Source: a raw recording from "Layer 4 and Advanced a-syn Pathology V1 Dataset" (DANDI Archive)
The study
Alpha-synuclein preformed fibrils, which seed Lewy-like aggregates, were injected into mouse primary visual cortex (V1), and neuronal calcium was imaged there in vivo, in layer 4 at 3-6 months after injection and in another mouse line at a later stage.

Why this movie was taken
It is one of many runs collected to follow activity over months; nobody chose it for what it shows, and it may be uneventful. It is a spontaneous run in live Scnn1a-Cre:GCaMP8s mouse 1238, 3 months after injection; whether this mouse got fibrils or was a control is not stated. GCaMP8s, mainly in layer 4 excitatory neurons, brightens when they fire; it does not label aggregates. Left: two-photon fluorescence, fixed contrast. Right: same field, rise above each pixel's 30th percentile in this clip (dF/F), black 0% to white +48%; fine speckle is noise, embossed edges are tissue motion. The clip covers 59.6 s (150 frames, each averaging 4 raw frames taken at 10 Hz), an excerpt of a 3000-frame run, so brief events are blurred. Frames were rigidly aligned and smoothed; bleaching was not corrected. Scale not recorded; orientation may be rotated or mirrored.

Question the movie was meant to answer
What spontaneous calcium activity, if any, do the labelled V1 cells show over this minute, where and when?

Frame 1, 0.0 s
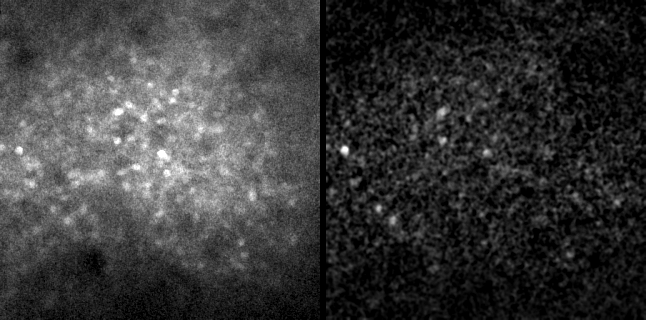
Layer 4 excitatory neurons of primary visual cortex receive thalamic input and pass it on through recurrent local connections and up to layer 2/3. Even without a patterned stimulus they fire, driven by thalamic input, cortical loops and arousal. Each spike opens voltage-gated calcium channels, and GCaMP8s brightens within tens of milliseconds, then decays over a fraction of a second, so a burst should last only a frame or two here. In other work, fibril-seeded alpha-synuclein disturbs synapses and excitability. This run samples spontaneous firing three months after injection, but with treatment unstated and aggregates unlabelled, it cannot by itself show pathology.

At the start, the network is sparsely active. Dozens of labelled somata sit in a diffuse haze, probably neuropil plus out-of-focus cells, and fade toward dim margins where expression, focus or overlying vessels may limit signal. Only a few cells rise clearly above their own baseline: one strongly, at the edge of the labelled patch, and several more weakly, including two neighbours beyond the main cluster and a few within it. Many of the brightest somata show little rise, so their brightness probably reflects high indicator content or resting calcium rather than current firing. No population-wide event is visible.

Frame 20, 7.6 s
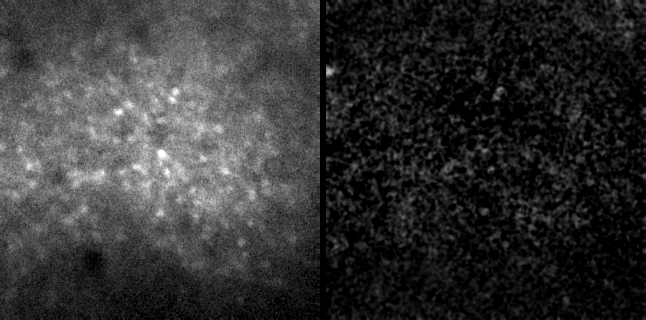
Firing in this layer 4 population passes between small, changing sets of cells and then appears to subside. The neuron at the edge of the patch rises further by 1.2 s, still stands out at 4.0 and 4.8 s, weakens from 5.2 s and is gone by 6.4 s. That outlasts a single GCaMP8s transient many times over, so it probably fired repeatedly for several seconds.

Around 1.2 s several neurons in the main cluster rise weakly together over a faint diffuse increase, perhaps shared excitatory drive reaching somata and neuropil. Single cells follow, one in the upper cluster at 5.2 s. At 6.0 s a group of neighbouring cells on the far side of the patch brightens over a local diffuse rise about 8% above the rest of the field. It halves by 6.4 s and is nearly gone by 7.2 s. This could be a brief shared input to a local group and its neuropil, but the tissue goes soft from about 5 s, so a focus shift may contribute.

By 7.6 s few cells stand out. Somata are still soft, so this lull may be partly a loss of focus rather than silence. A spot at the very border may be a cell or an alignment edge effect.

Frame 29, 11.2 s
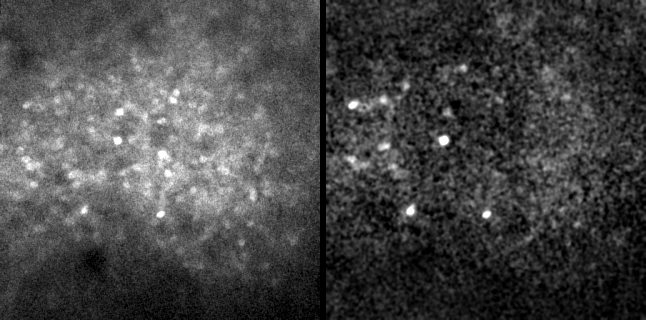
The lull gives way to sustained firing in a sparse, scattered set of layer 4 neurons, recruited over about 1.5 s. A cell near the dim margin begins to rise at 8.0 s, is strong by 8.8 s and peaks at 9.6 s, about 80% above its baseline. A second along that margin is faint at 8.8 s and strong by 9.6 s, when a third, within the cluster, also stands out. All three are still bright at 11.2 s, so they probably fired repeatedly, since single GCaMP8s transients would have decayed. Another neuron across the cluster rises at 8.8 s and declines slowly, with more than half its rise left at 10.4 s, so it too probably kept spiking for a while.

From 8.8 s several neurons on one flank are active too, with a short streak of raised signal among them, suggesting shared local drive, while most labelled cells stay near baseline. The tissue sharpens again at about 8 s, yet these rises are much larger than that change and their onsets are staggered, which fits firing better than one focus shift.

The whole field now dims and brightens abruptly by 15-20%, about equally in the patch and in poorly labelled tissue, which points to imaging fluctuation.

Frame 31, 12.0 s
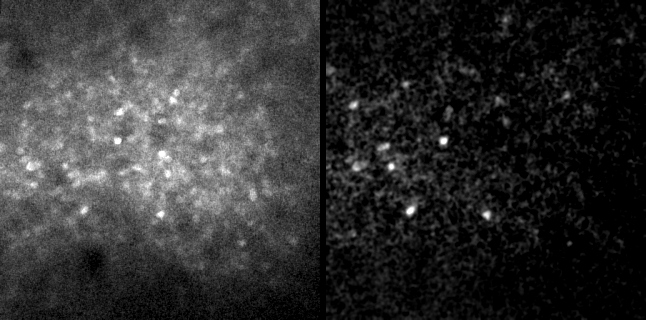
The same sparse set of layer 4 neurons keeps firing while its active neighbours on one flank change. Both cells along the dim margin and the one within the cluster are still well above baseline at 12.0 s. Allowing for a fall in brightness across the whole field, none is weaker than at 11.2 s: the first margin cell holds near 50% above its baseline, down from its peak at 9.6 s, and the other two hold at roughly 35%. Their activity has now lasted 2.4 s or more, which strengthens the case for repeated spiking at a fairly steady rate.

On the flank, one neuron appears at 11.6 s and is stronger at 12.0 s, while another dims and its close neighbour fades. This turnover suggests that cells sharing local drive fire at different times rather than as one synchronous group.

The diffuse signal falls sharply between 11.6 and 12.0 s, even in poorly labelled margins, so this is an imaging fluctuation and not good evidence of network-wide silencing.

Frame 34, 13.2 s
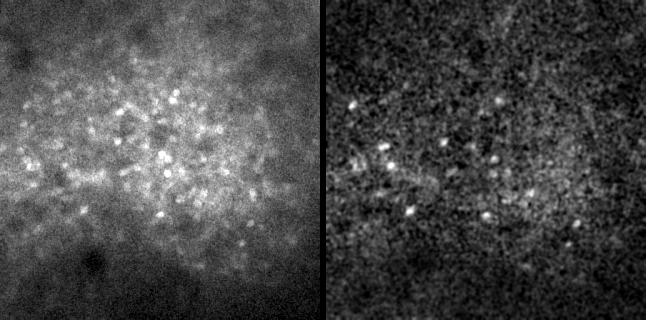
The sustained firers begin to decline unevenly, and a few other layer 4 neurons become active. Every cell looks dimmer at 12.4 s, but so does the whole field by the same proportion, so that dip is imaging fluctuation. With that allowed for, the margin neuron farther from the active flank holds its level through 12.8 s and then falls by nearly half at 13.2 s. The cluster neuron halves by 12.8 s and the other margin neuron declines gradually, so firing has probably slowed in all three, though each still stands out at 13.2 s.

The flank neurons stay raised throughout, which suggests continued spiking rather than separate bursts. At 13.2 s, a neuron near the margin on the opposite side also becomes distinct, along with weaker ones in the cluster. The background rises everywhere, even where few cells are labelled, and somewhat more on that side. Some cluster rises may therefore reflect brightness changes, or perhaps neuropil input; this is not a clear population event.

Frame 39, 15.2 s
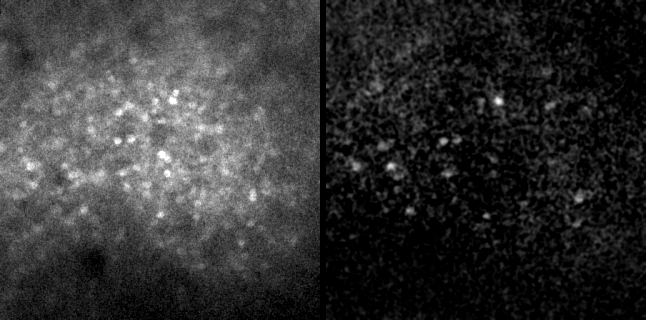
Firing in this sparse layer 4 ensemble passes from the two margin neurons to cells in the cluster and on the flank. Both margin neurons are still strong at 13.6 s, drop sharply by 14.0 s and are weak thereafter, so their sustained firing has probably largely ended.

The cluster neuron instead stays strong from 13.6 to 14.4 s before weakening, so the slowing I inferred earlier was only temporary. As it declines, one flank neuron that had dimmed by 14.4 s rises again at 14.8 s, probably with a new burst. At 15.2 s a neuron in the upper cluster, weakly active throughout, becomes the strongest, and a cell right beside the cluster neuron becomes distinct. Both rise against a low background, which favours firing over a general brightness change.

The weak cluster rises at 13.2 s mostly fade by 14.0 s as the background falls, so they remain ambiguous. Staggered timing again argues against a synchronous population event.

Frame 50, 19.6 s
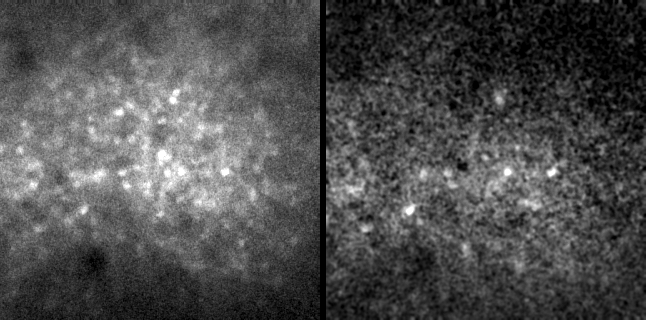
Firing in layer 4 narrows to a few persistent cells, lapses, then resumes in a different sparse set. The upper-cluster neuron stays strong from 15.2 to 17.6 s, too long for one GCaMP8s transient, so it probably spikes repeatedly before fading at 18.0 s. The cluster neuron and its close neighbour remain active through 16.8 s, while most flank activity subsides by then.

After a near-quiet spell, a neuron on the far side of the cluster emerges at 18.0 s and is still raised at 19.6 s, suggesting continued firing. At 19.2 s the margin neuron nearer the earlier active flank, which fired from 8 to about 16 s, comes back and is strong by 19.6 s, with a central neuron also standing out. The same cell bursting again after a few seconds suggests it is especially excitable or well driven.

Somata are soft from 17.6 to 19.2 s, so the quiet spell may be partly lost focus. The cluster pair is unresolved even in raw fluorescence, and a dark spot appears near the centre. The diffuse rise at 19.6 s reaches the poorly labelled lower margin, so neither the pair's silence nor a population event is established.

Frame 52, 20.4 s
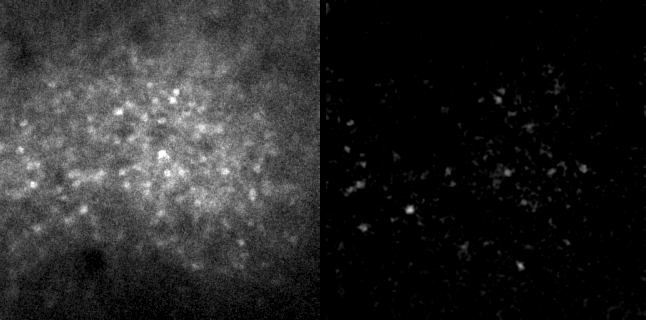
The cells that stood out together at 19.6 s now separate, which fits overlapping bursts in individual layer 4 neurons better than one lasting network event. The margin neuron nearer the earlier active flank is strongest at 20.0 s and remains the clearest cell at 20.4 s, more than a second after it returned, probably through repeated spiking. The far-side and central neurons look much fainter by 20.4 s, but most of that fall is shared with the whole field, so they are probably still modestly active. A neuron near the lower margin becomes distinct at 20.0 s and still stands out at 20.4 s, and several flank cells appear at 20.0 s and remain weakly raised.

The tissue comes back into focus between 19.2 and 20.0 s, which may help several of these cells appear together. The diffuse signal then collapses at 20.4 s even in poorly labelled margins, so this is mainly an imaging fluctuation that exaggerates every cell's fall, not network silencing.

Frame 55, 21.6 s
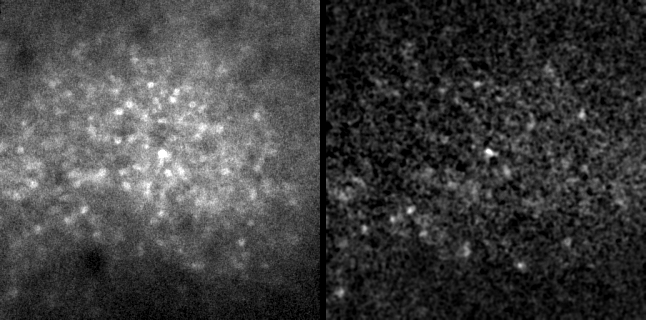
Firing in layer 4 passes from the recurring margin neuron to a few other cells, without a population event. The margin neuron has dropped by 20.8 s and stays at about that lower level through 21.6 s even as the background recovers, so its spiking has probably slowed without stopping. A close neighbour becomes distinct at 21.2 s and persists, while the lower-margin neuron still stands out, suggesting continued spiking. Another cell between them and one at the far corner of the field also persist.

At 21.6 s one of the brightest somata, near the cluster centre, rises abruptly, probably with a new burst. High resting fluorescence therefore need not mean a cell is inactive. Focus is steady over this interval, so refocusing does not explain this rise. Meanwhile several cells raised at 20.4 s lose prominence.

The diffuse signal climbs from one side until it covers even poorly labelled margins, so it is mainly an imaging fluctuation, not network-wide recruitment.

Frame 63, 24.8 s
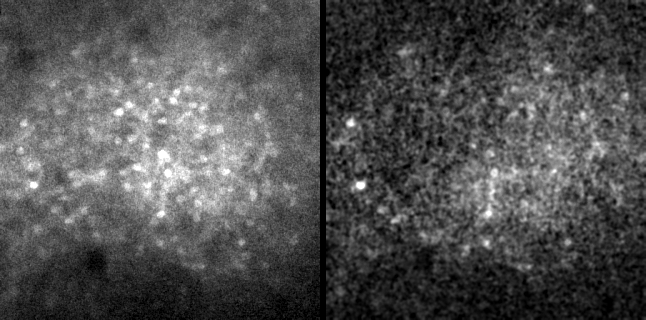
A few layer 4 neurons carry the activity here, some in short bursts and one for seconds. The bright central soma is still strong at 22.0 and 22.4 s, falls to little more than half by 22.8 s and is nearly at background by 24.0 s, as expected when spiking winds down and calcium clears. By 22.8 s a neuron at the edge of the patch has become strongly active. It stays so through 24.8 s, even when the background collapses at 22.8 s, so it probably spikes repeatedly. A nearby cell, modestly raised at 21.6 s, is strong at 23.2 and 23.6 s and fades by 24.4 s. The far-side neuron seen at 18-20 s rises again from 22.4 s, peaks at 23.2 s and weakens by 23.6 s, a second bout in the same cell.

At 24.8 s a second edge neuron brightens, as does one below the cluster centre, at or right beside the margin neuron farther from the flank that fired around 9-13 s. A thin line running up from it could be a dendrite or a tissue edge. The diffuse rise, strongest on the opposite side, also reaches poorly labelled margins, so it is probably mostly imaging fluctuation, although some shared neuropil input cannot be excluded.

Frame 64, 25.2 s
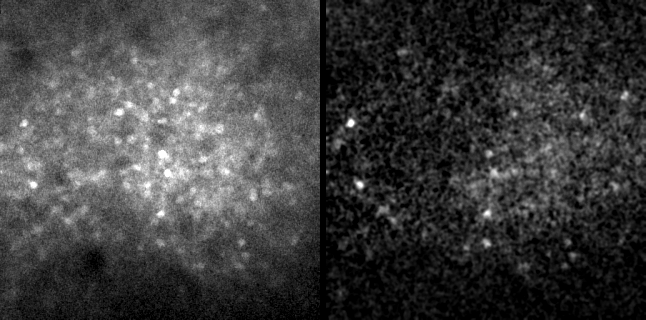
A few layer 4 neurons keep firing while the rest of the labelled population shows no clear recruitment. Both edge neurons still stand far above baseline at 25.2 s: the upper one has climbed well above its level at 24.8 s while the lower one is unchanged, so neighbouring active cells are probably spiking on their own schedules. The neuron below the cluster centre and a weaker one beneath it also persist as the background falls, which favours real calcium rises. On the opposite side, two neurons near the patch margin become more distinct, perhaps with small new bursts.

The thin line above the cell below the centre has nearly vanished while its soma stays bright. The tissue has neither shifted nor lost focus between these frames, so movement does not explain the change. A dendritic calcium signal that cleared faster than the somatic one remains possible, but one averaged frame on a raised background cannot establish it. The diffuse fall reaches poorly labelled margins and is not evidence of network silencing.

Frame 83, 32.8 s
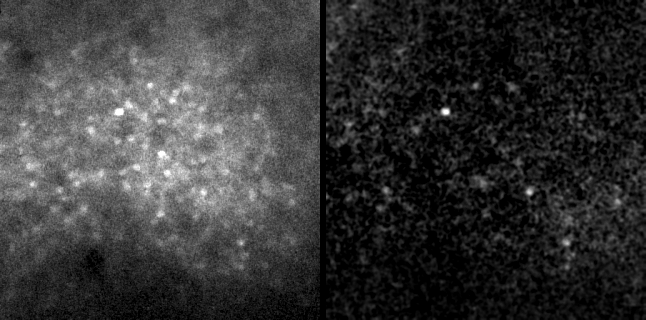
Firing in layer 4 passes from the edge neurons to a different sparse set of cells, led by one soma in the upper cluster. The lower edge neuron weakens from about 26 s. The upper one stays strong through 27.6 s and is gone by 30.4 s, so its spiking probably stopped. The upper-cluster soma, only modestly raised at 27.6 s, is strong by 28.4 s and stays at the top of the display range through 32.8 s, so its true peak cannot be placed. It stays bright as the background falls, which suggests repeated spiking over more than 4 s rather than a focus change.

Its neighbours follow other schedules: a bright central soma stands out at 30.4 s and has faded by 32.8 s, while a cell higher in the cluster peaks at 31.6 s. The margin neuron below the centre that fired around 9-13 s is lost by 30.4 s but distinct again by 31.2 s, and a lower-margin cell strong at 26.4 s is modestly raised again at 32.8 s. Both probably fire recurrent bursts. Another cell on the far side stands out from 32.0 s, but no synchronous population event appears.

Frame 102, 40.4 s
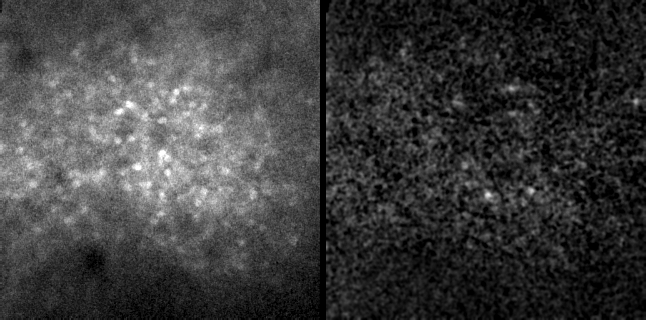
Firing in layer 4 shifts from the upper-cluster soma, which drops by about half at 34.0 s, stays modestly raised to 35.6 s and fades by 36.4 s, so its spiking slows before it ends. The margin neuron below the cluster centre, the same cell that fired around 9-13 s and at 31.2 s, takes over. It is very strong from 33.6 to 36.0 s and still the clearest cell at 36.8 s, when the background collapses everywhere. That collapse is an imaging fluctuation, yet this soma stands out through it, so its calcium rise is real. It is weak by 38.0 s, as expected once spiking stops and calcium is cleared.

A neuron on the far side of the cluster jumps up at 35.2 s and declines over the next 2 s. One at the outer upper side of the patch peaks at 38.8 s. At 39.2 s several scattered cells are raised together, including a different soma just above the below-centre neuron, but a lower-margin cell was already active at 38.0 s, so onsets are staggered, although some shared drive is possible. By 40.4 s most have faded, while that soma and a neighbour persist weakly. Streaked cells in the upper cluster suggest tissue motion, and the diffuse rise is not clear recruitment.

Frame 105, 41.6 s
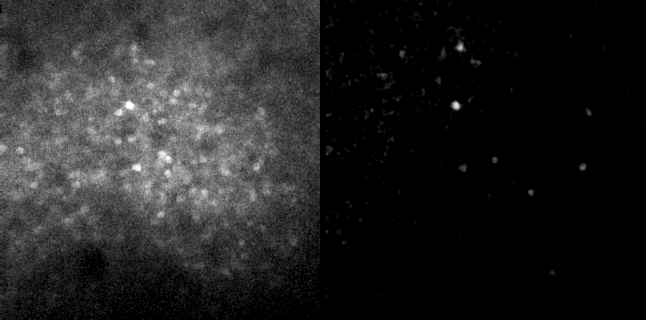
Firing in layer 4 passes to another scattered set of cells. A neuron near the far margin of the patch jumps from background to the strongest signal at 40.8 s, then declines through 41.6 s, as expected when a burst ends and calcium is cleared. One of the brightest upper-cluster somata instead climbs steadily and leads at 41.6 s, so its spiking probably continues or accelerates. A cell higher up also strengthens, from 41.2 s.

Two central somata become distinct at 40.8 s and weaken by 41.6 s. Their shared onset with the margin neuron could reflect common drive, but the streaked cells of 40.4 s also become rounder then, so recovery from motion may contribute. The soma below the centre fades away, while its neighbour persists.

The diffuse signal collapses even in poorly labelled margins, so this is mainly imaging fluctuation rather than silencing. The upper-cluster soma rises against that fall, which makes real firing likely.

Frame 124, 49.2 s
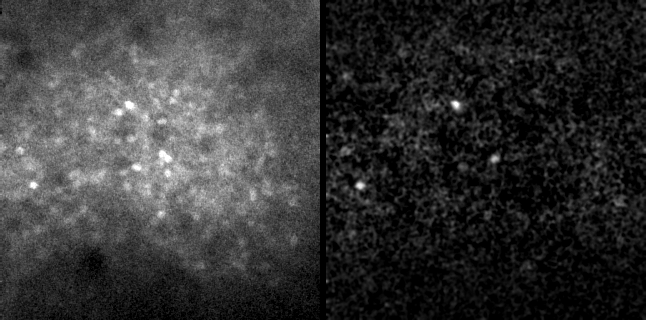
Firing in layer 4 first thins out, then concentrates in one neuron at the outer edge of the labelled patch, before an earlier participant bursts again. The upper-cluster soma that led at 41.6 s weakens by 42.8 s, partly recovers at 44.0-45.6 s and then sinks again, so its spiking probably slowed without stopping. The cell above it also dips, is active again from 44.0 to 45.2 s and declines by 46.8 s, probably firing intermittently.

The edge neuron is the lower of the two active around 25 s. It is at background at 44.0 s, rises at 45.2 s, and is by far the strongest at 45.6 and 46.8 s, brightening clearly in raw fluorescence too. It weakens by about a third at 47.6 s but stays well above baseline through a field-wide signal drop and is still strong at 49.2 s, which fits sustained spiking at a varying rate.

By 49.2 s the upper-cluster soma has surged again and a central soma is distinct; the edge neuron seen at 0-5 s is also briefly raised from 48.8 s. The background rises too, even in poorly labelled margins, but far less than these somata. A few active cells among many quiet ones do not make a population event, though some shared drive is possible.

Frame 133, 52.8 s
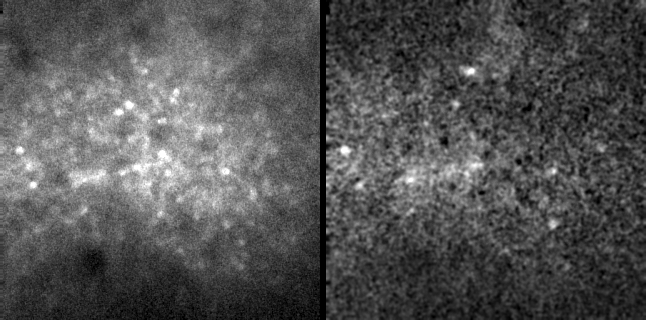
Two layer 4 neurons carry nearly all the clear activity for about 2 s, then wind down on different schedules as a scattered set of other cells appears. The edge neuron and the upper-cluster soma remain strong at 50.4 and 51.2 s while the background falls almost to nothing, so both are probably still spiking. The upper-cluster soma weakens around 52.0 s, flares again at 52.4 s and falls by 52.8 s, probably with one more burst. The edge neuron holds until 51.6 s, then drops sharply by 52.0 s, as expected when spiking slows and calcium is cleared. The central soma declines from 49.2 s and is only weakly raised by 51.2 s.

At 52.8 s another edge neuron, the one active at 0-5 s, one at the top of the cluster and two on the far side stand out, with a diffuse band along the lower flank. Shared drive to somata and neuropil could produce this, but the tissue is slightly soft, some somata are streaked, dark spots replace others and poorly labelled margins brighten too. Motion or focus may therefore contribute, and a population event is not established.

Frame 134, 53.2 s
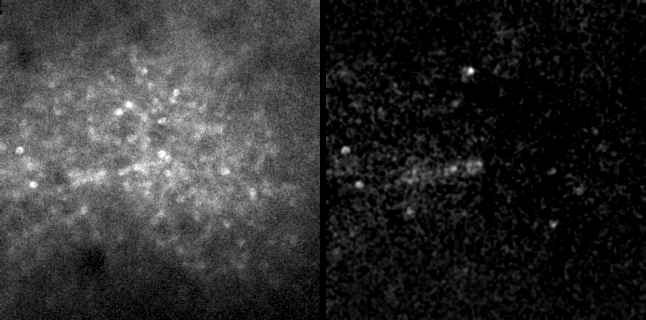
A small set of layer 4 neurons keeps its calcium raised as the field-wide signal collapses. The neuron at the top of the cluster remains the strongest, so it is probably still spiking. The edge neuron that led at 52.8 s is weaker but distinct, and its lower neighbour still stands out, now as a round soma. The two far-side cells are faint, which fits brief bursts ending, although the collapse reaches even poorly labelled margins and exaggerates every fall.

The band along the lower flank persists as a chain of patches toward the centre, while most tissue around it is near baseline. This strengthens the case for a local calcium rise, probably in neuropil and a few clustered cells sharing input. Somata are rounder and dark spots have gone, so motion has eased, but the band follows a bright boundary in raw fluorescence, where a small residual shift could also raise the signal. It remains a local rise at most, not a population event.

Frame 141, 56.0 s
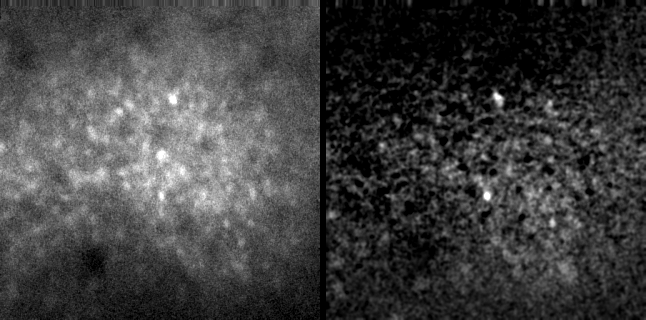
Firing in layer 4 dies away in one sparse set of cells, then two others may begin bursts, although loss of focus complicates both. The neuron at the top of the cluster has halved by 53.6 s and is lost by 54.0 s, so its burst probably ended. The edge neurons fade by 54.0 s, while the margin neuron nearer the flank, active earlier at 8-16 and 19-23 s, is raised again from 53.2 to 54.0 s, along with a cell on the upper flank. By 54.4 s almost nothing remains above baseline, but field-wide dimming and soft somata exaggerate this quiet.

The lower-flank band narrows to a line at 53.6 s, is nearly gone at 54.0 s and vanishes by 54.4 s. The field has barely moved sideways, so lateral motion does not account for it; a brief local calcium rise and a slight focus change both remain possible.

The upper-cluster soma that led at 15-17.6 s strengthens from 55.2 to 56.0 s, when the soma just below the centre that burst at 39.2 s also brightens abruptly. Both brighten in raw fluorescence, consistent with bursts, but many somata soften or leave dark spots as focus reaches its worst point at 56.0 s. Neither paired firing nor diffuse recruitment is established.

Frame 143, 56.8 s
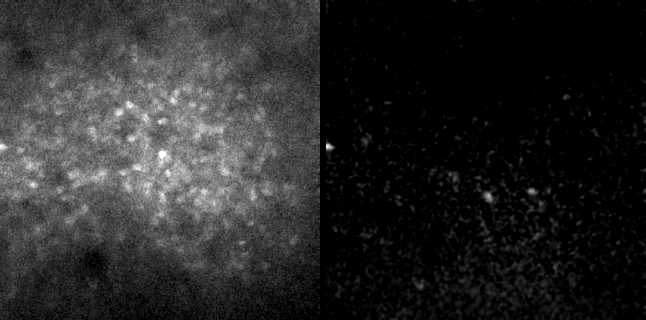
Firing in layer 4 shrinks to two or three neurons as the tissue settles back into focus. The upper-cluster soma, strong at 56.0 s, is lost by 56.4 s, just as somata sharpen and the dark spots largely disappear. A burst may have ended with calcium clearing, but the focus shift probably inflated its rise, so its pairing with the soma below the centre is weaker than it looked.

That lower soma also drops sharply at 56.4 s, yet remains distinct at 56.8 s as the background collapses. Its rise is not falling further once brightness is allowed for, which favours continued slower spiking. A neuron toward the far side of the cluster, faintly raised at 55.6 s, stands out at 56.4 s and persists through the same collapse, which fits a new burst. A soma at the field border also brightens, in raw fluorescence too, though an alignment edge effect could contribute.

The collapse reaches poorly labelled margins, so it is mainly imaging fluctuation rather than network silencing.

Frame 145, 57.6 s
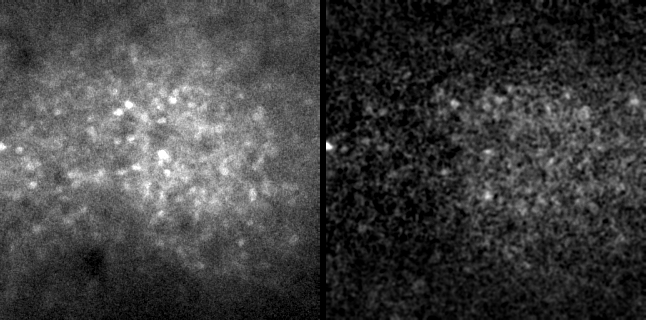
Firing in layer 4 stays confined to a few neurons, one burst ending while another cell's activity continues. The neuron toward the far side of the cluster is fading at 57.2 s and lost by 57.6 s, so its bout, first hinted at 55.6 s, lasted at most about 1.5 s before its calcium cleared. The soma below the centre stays distinct through both the low background at 57.2 s and the rise at 57.6 s. Its calcium has now been raised for over a second since the sharp drop at 56.4 s, which favours continued slow spiking over simple decay. The border soma also persists, but alignment remains a concern.

At 57.6 s an upper-cluster soma, a bright central one and a neuron at the far margin become modestly distinct, perhaps with small new bursts. The diffuse rise begins on that far side and spreads even into poorly labelled tissue, so imaging fluctuation probably inflates these rises. It does not show a population event.

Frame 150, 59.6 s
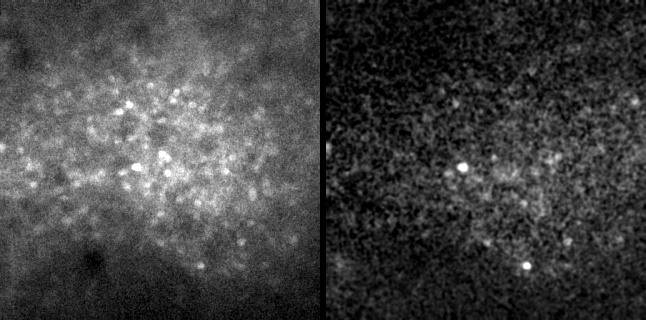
Firing in layer 4 passes from the soma below the centre to a scattered group that becomes active within about a second, and two cells then dominate. The soma below the centre stays distinct through 58.4 s and is lost by 58.8 s, so its run of spiking probably ended. A central soma is bright at 58.8 and 59.2 s but faint at 59.6 s, a brief burst. A soma beside the centre jumps from background to very strong at 59.2 s, while a lower-margin neuron, weakly raised at 58.8 s, surges. Both brighten in raw fluorescence and stay strong at 59.6 s, as most others fade against a rising background, so real bursts are likely.

Shared drive could explain the clustering at 59.2 s, but somata sharpen after a soft frame at 58.4 s, so refocusing contributes. The border soma's disappearance at 58.4 s and return at 58.8 s strengthens the alignment concern.

Overall, this minute shows sparse, staggered, recurring bursts, with no established population event.

